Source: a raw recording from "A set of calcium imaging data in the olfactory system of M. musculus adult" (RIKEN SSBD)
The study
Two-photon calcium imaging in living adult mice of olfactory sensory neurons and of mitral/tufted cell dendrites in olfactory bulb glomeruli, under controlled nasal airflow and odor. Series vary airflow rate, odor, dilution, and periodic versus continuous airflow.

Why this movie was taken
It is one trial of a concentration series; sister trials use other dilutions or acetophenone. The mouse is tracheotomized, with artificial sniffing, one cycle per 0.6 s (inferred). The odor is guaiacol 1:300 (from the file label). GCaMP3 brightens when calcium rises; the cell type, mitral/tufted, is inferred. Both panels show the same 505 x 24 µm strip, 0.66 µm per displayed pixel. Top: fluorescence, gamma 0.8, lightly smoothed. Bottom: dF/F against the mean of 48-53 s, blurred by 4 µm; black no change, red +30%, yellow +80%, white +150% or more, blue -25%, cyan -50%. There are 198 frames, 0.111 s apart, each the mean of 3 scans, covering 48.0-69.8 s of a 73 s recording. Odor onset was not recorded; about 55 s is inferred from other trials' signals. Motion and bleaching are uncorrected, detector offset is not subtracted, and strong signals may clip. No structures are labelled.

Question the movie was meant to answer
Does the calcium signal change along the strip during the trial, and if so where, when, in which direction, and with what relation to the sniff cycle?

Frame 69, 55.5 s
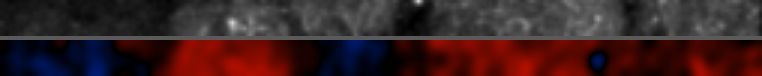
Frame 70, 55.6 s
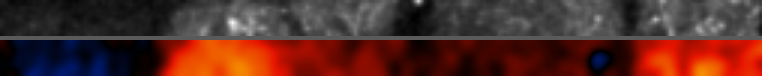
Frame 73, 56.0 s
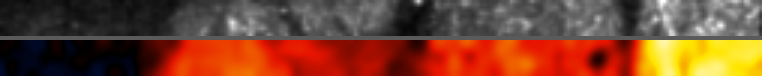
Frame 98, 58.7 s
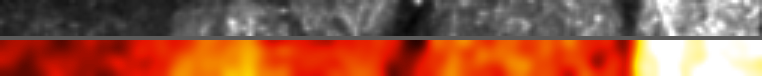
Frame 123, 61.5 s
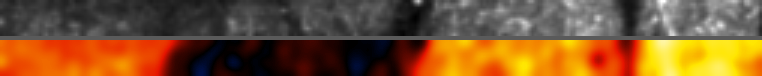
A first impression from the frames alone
Slowly building response that outlasts the odor, after an early dip and a missed sniff peak. Frames: this tissue falls a few percent below baseline as others rise at 55.3-56.1 s, climbs from about 56.5 s, steepens as its neighbour weakens, reaches about 55-60% after the strong response ends, and is still near 50% at 69.8 s. Small puncta barely visible before odor stand out late, so identifiable structures brighten and not only haze. Notes: the acetophenone trial barely changes it. Inference: it could receive slow, low-affinity or slow-clearing odor input, or be disinhibited, or have persistent network activity. The neighbour's fast fall shows GCaMP3 decay alone cannot explain an 8 s plateau, if clearance is similar.

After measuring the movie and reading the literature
Smell response builds slowly and outlasts the odor
In one trial, one patch of a mouse's smell centre hardly reacted when an odor arrived, then brightened over about five seconds and stayed bright for at least eight seconds after the odor seemed to stop, flickering later in each sniff than before.

The decisive tests are missing: odor at the nostril, sensory-terminal imaging, blank air and repeat guaiacol trials. What follows is one patch in one trial, with one imperfect comparison movie; the cause is untested.

The dim patch at one end of this strip of mouse olfactory bulb keeps its own timetable. At odor arrival its mean falls to about -2%, barely outside its earlier range. Its sniff rhythm weakens while the adjacent patch's strengthens, but only 2 of 3 windows fall below every pre-odor window, so the missed sniff peak is likely, not firm.

The climb and plateau are firm. The patch rises fastest at 58.5-59.1 s, reaches about 40% by the end of the pulse, steps up at 61.5-61.8 s, holds near 55% and is at 48% at 69.8 s. Puncta and background rise with the same fine pattern. Lateral drift, repeated frames and clipping do not explain it; axial drift was not measured. The 4 um blur and 0.33 s averaging cannot make a change about 80 um wide and seconds long, though they mix the border columns. Unsubtracted detector offset makes percentages approximate. The excerpt hides the return to baseline.

Two measurements qualify the first reader's account. Persistence is shared: 3 of 5 patches stay up after odor and the neighbour stays down. And the late signal is sniff-driven, about 0.12 s later than before, in 11 of 11 windows relative to the fibrous patch, so it is not just a calcium tail.

Evidence against a guaiacol-specific reading: a smaller later shift follows acetophenone too, without any plateau; the dim rhythm per unit brightness is unchanged; the fibrous patch stays about 15% down after acetophenone. Acetophenone also removes the dim patch's rhythm in 8 of 8 windows during odor, and no ramp follows although the neighbour is strongly inhibited. Loss of neighbour activity alone is therefore not sufficient, in that one movie.

The best-supported account (inferred, about 50%) is late recruitment by a strong odor plus residual guaiacol. The fast fall of the brightest patch, to about 30% within 1.2 s, argues for little remaining odor and keeps a circuit after-effect close (about 33%).

Slow facilitation, slow return and recruitment of slow responses are published (PMC8059884), as are post-odor dendritic states lasting seconds (PMC13066794). The probable source, Iwata et al. 2017, could not be read. What is left is a combination: a plateau peaking after the pulse with a changed sniff phase, in one patch.

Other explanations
1. Circuit after-effect without residual odor (about 33%). For: dim patch peaks after the pulse; a late phase and a negative fibrous after-effect also follow acetophenone; published post-odor dendritic states (PMC13066794). Against: main and far patches were strongly excited both during and after the pulse, not inverted.
2. Disinhibition as the neighbour weakens (about 10% as main cause). For: neighbour falls 51 to 22% during the climb; dim steps up at 61.5-61.8 s. Against: acetophenone holds the neighbour at about -26% with no dim rise, 0 of 1. Not excluded if guaiacol input is also needed.
3. Spill or out-of-focus light from the neighbour (<3%). For: before odor the two fluctuate together, r = 0.72 and 0.61, so some mixing is possible then. Against: r = -0.4 during guaiacol; the late image is the dim patch's own puncta. Border columns 44 and up are mixed.
4. Focus or motion (<3%). Small shifts, same fine pattern; axial drift was not measured directly.
5. GCaMP3 decay only (<3%). The far patch falls in about 1 s while the dim patch is still climbing. Slower decay alone could add only a small lag to an already filtered 0.6 s rhythm (inference).

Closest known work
Nearest: PMC8059884 (opened): glutamate and calcium at mitral/tufted dendrites show slow facilitating rises, prolonged increases returning slowly after offset, and, at higher concentration, slowly increasing responses in weakly responsive glomeruli. Same: ramp, slow return, cell class. Left as new: a plateau peaking after the pulse with a changed sniff phase, in one glomerular patch of one trial.
PMC13066794 (opened): awake mice, two-photon calcium in mitral/tufted glomerular dendrites, 5 s odors; ON and OFF patterns anticorrelated and persisting for seconds. Differs: no fixed artificial sniff; here three patches stay up together.
PMC3578271 (opened): juxtaglomerular OFF and inhibited cells; OFF cells track offset, but this climb starts during odor.
PMC5890244 (opened): diverse sister-cell responses, first sniff only.
PMC11908152 (offset terms searched, no match).
PMC4585128 (abstract only): habituation after prolonged odor.
Not opened, seen in a reference list: Pirhayati et al. 2024 J Neurosci, 'Dense and persistent odor representations in the olfactory bulb of awake mice'; its title suggests that persistence is already described.

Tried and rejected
Top-panel intensities give inflated changes (about 160%) because of display offset; magnitudes come from the bottom panel, phases agree in both. A traveling onset from the neighbour side: columns 0-43 reach 25% within about 0.35 s and 10% within about 0.7 s, with early onset only in border columns from 44 on, so a mixed edge rather than a wave. Withdrawn on rechecking: a lost rhythm as a firm finding (2 of 3 windows), a stronger late rhythm (unchanged per brightness), and a later phase in the far patch (ambiguous half-cycle). Spill-over, lateral motion and black clipping rejected. One search failed at the limit.

